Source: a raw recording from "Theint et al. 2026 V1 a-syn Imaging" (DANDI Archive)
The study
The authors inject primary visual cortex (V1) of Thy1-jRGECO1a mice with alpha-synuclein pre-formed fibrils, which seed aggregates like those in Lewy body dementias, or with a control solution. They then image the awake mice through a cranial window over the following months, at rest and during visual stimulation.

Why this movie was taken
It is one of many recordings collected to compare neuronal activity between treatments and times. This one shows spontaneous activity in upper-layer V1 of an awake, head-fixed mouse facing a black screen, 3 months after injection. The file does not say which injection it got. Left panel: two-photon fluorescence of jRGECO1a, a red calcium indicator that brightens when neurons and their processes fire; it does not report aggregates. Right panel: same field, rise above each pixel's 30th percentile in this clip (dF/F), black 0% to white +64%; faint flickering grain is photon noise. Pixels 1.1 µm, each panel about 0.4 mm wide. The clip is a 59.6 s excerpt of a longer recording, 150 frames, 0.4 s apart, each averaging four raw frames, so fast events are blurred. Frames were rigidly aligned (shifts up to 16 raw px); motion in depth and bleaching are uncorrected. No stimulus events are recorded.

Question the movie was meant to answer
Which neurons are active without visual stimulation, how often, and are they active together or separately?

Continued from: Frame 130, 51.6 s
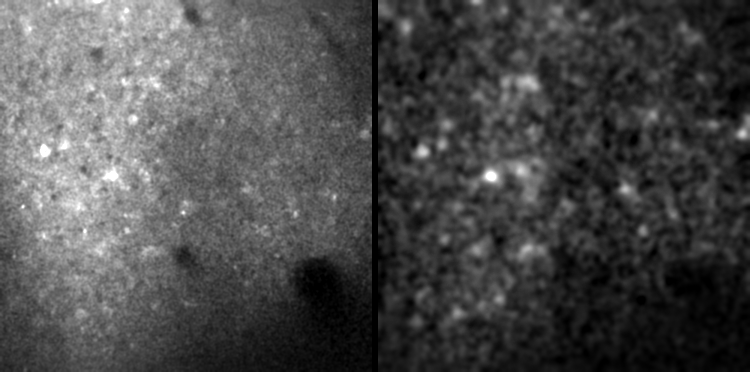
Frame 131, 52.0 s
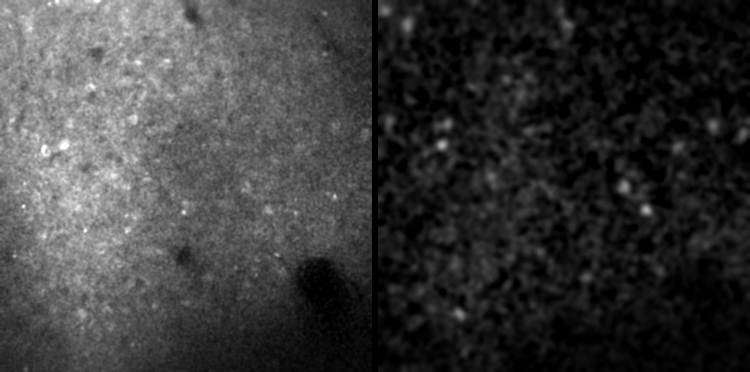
The broad rise at 51.6 s fades to less than half within 0.4 s, leaving sparse activity in scattered neurons. The strongest neuron keeps a bit under half of its signal, and the haze beside it thins, as expected when a shared drive ends and calcium is cleared. The cell about 75 µm away, raised since 50.8 s, falls to a weak level; its filled look gives way to a bright rim around a darker centre, probably because the firing cytoplasm no longer swamps the indicator-poor nucleus, though a slight focus change could help. The fine points are as sharp as before, so the fall is mostly the end of activity.

Several cells outlast the rise. A close pair near the rimmed cell is up, one of its neurons stronger than at 51.6 s, and a neuron in the middle of the field holds most of its signal. Another, about 35 µm from the middle one, switches on only now, in a fresh burst. These neighbours again differ in when they start and stop, which suggests that local circuits set each cell's timing within the shared drive.

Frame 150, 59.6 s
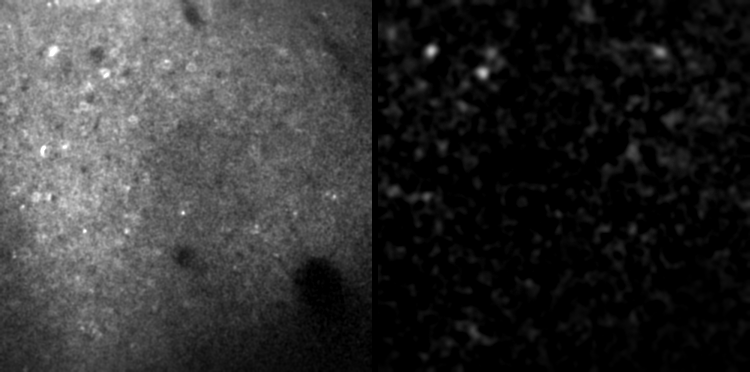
Upper-layer V1 briefly recruits a local group, then ends the clip in sparse firing. From 52.4 s the stronger cell of the pair raised at 52.0 s becomes one of the most active neurons, staying bright until 56.0 s, when it peaks against dark neuropil. With an indicator this fast, nearly four seconds of signal means sustained or rapidly repeated bursts. The rimmed neuron about 22 µm away and cells toward the upper edge, one of them strong from 53.2 to 54.8 s, overlap with it while neuropil lifts at 52.8 and 54.8 s, probably through shared local input. The group then separates: the sustained neuron drops to its resting brightness by 57.2-57.6 s, fires once more at 58.0 s and fades again.

An upper neuron raised at 54.4 s, but not at 56.0 s, is raised again from 57.2 s, peaks at 58.8 s and is still bright at 59.6 s, when others about 60 and 250 µm away have joined. Altogether, sparse, repeated and partly overlapping firing is the usual state here, interrupted now and then by brief shared rises in which neuropil and a larger set of neurons brighten together.

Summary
Upper-layer V1 pyramidal neurons admit calcium when they spike, jRGECO1a brightens, and the signal fades fast: in Thy1-jRGECO1a mice it halves in about 0.15 s (PMC6181368). Cells that stay bright for seconds are therefore still firing, and a broad rise can end within one 0.4 s frame. With no visual stimulus, firing here must come mainly from recurrent circuits and internal state. The network began sparse at 0.0 s. A mild field-wide neuropil rise with a local pair came at 7.2-8.0 s, and a broader episode began in the neuropil at 10.8 s. A larger one followed at 16.8-17.2 s. From 21.2 s the tissue moved, neuropil climbed, and strong displacement hid activity at 24.0 s; at 25.6 s neuropil was still high on a restored plane. A local trio then fired unevenly (26.0–30.4 s). Brief neuropil volleys at 30.8, 41.6 and 48.4 s, and a slower rise to 51.6 s, occurred while nearly all fine points stayed sharp, so they were probably real rather than depth motion. Between them, neurons fired singly or in small groups, some repeatedly. The clip ended with sparse firing: three neurons stood out at 59.6 s. Arousal or movement may have supplied shared drive, but behaviour was not recorded in the clip.

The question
The movie answers this in part. Of about 150 soma-sized sites that brightened clearly at least once, about five were active at a time. Most had one to three events in the minute; the most active had about 15 and was up in roughly a quarter of the frames. Another fired in three bouts (31.2–32.4, 33.6–34.0 and 37.6 s). These counts are rough, because one minute is short, 0.4 s frames merge bursts and dim cells are missed. Firing was mostly separate, with brief episodes of togetherness. The best broad co-activity is at 16.8–17.2 s (about 15–17 neurons) and 48.4 s (about 19), more than independent firing at the same rates would give. The rises at 30.8 and 41.6 s were mainly neuropil. Synchrony at 12.0 s and 21.2–25.2 s is uncertain, because the tissue shifted. No treatment effect can be inferred.

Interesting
1. Neighbouring neurons often took turns instead of firing as a block (12.8, 26.0–30.4, 35.2–38.8 s). They may share input but differ in excitability or inhibition. I am fairly sure of the staggering and unsure of its cause. Faster volumetric imaging with interneuron silencing, compared against shuffled spike times, would test it.

2. Neuropil volleys rose and fell within one or two frames (30.8, 41.6, 48.4 s), and some neurons peaked only one frame later (31.2, 42.0, 48.8 s). A shared input may reach dendrites everywhere and drive some cells to fire after a delay. I am moderately sure of the volleys and unsure of the delay, with three examples. Pupil and running records, faster frames and imaging of incoming axons would test it. At 21.2 s displacement began no later than the neuropil rise, so this clip gives no sign that activity preceded movement.

3. Some small, sharp points persisted throughout (0.0–59.6 s) when the plane was stable, whatever nearby somata did. They could be autofluorescent granules or lysosomal indicator, which is known for jRGECO1a (PMC4846379) and for these mice (PMC6181368). I am fairly sure they do not track spiking, but unsure what they are. Spectral imaging, then lysosomal and phospho-synuclein staining of the same tissue, would identify them.

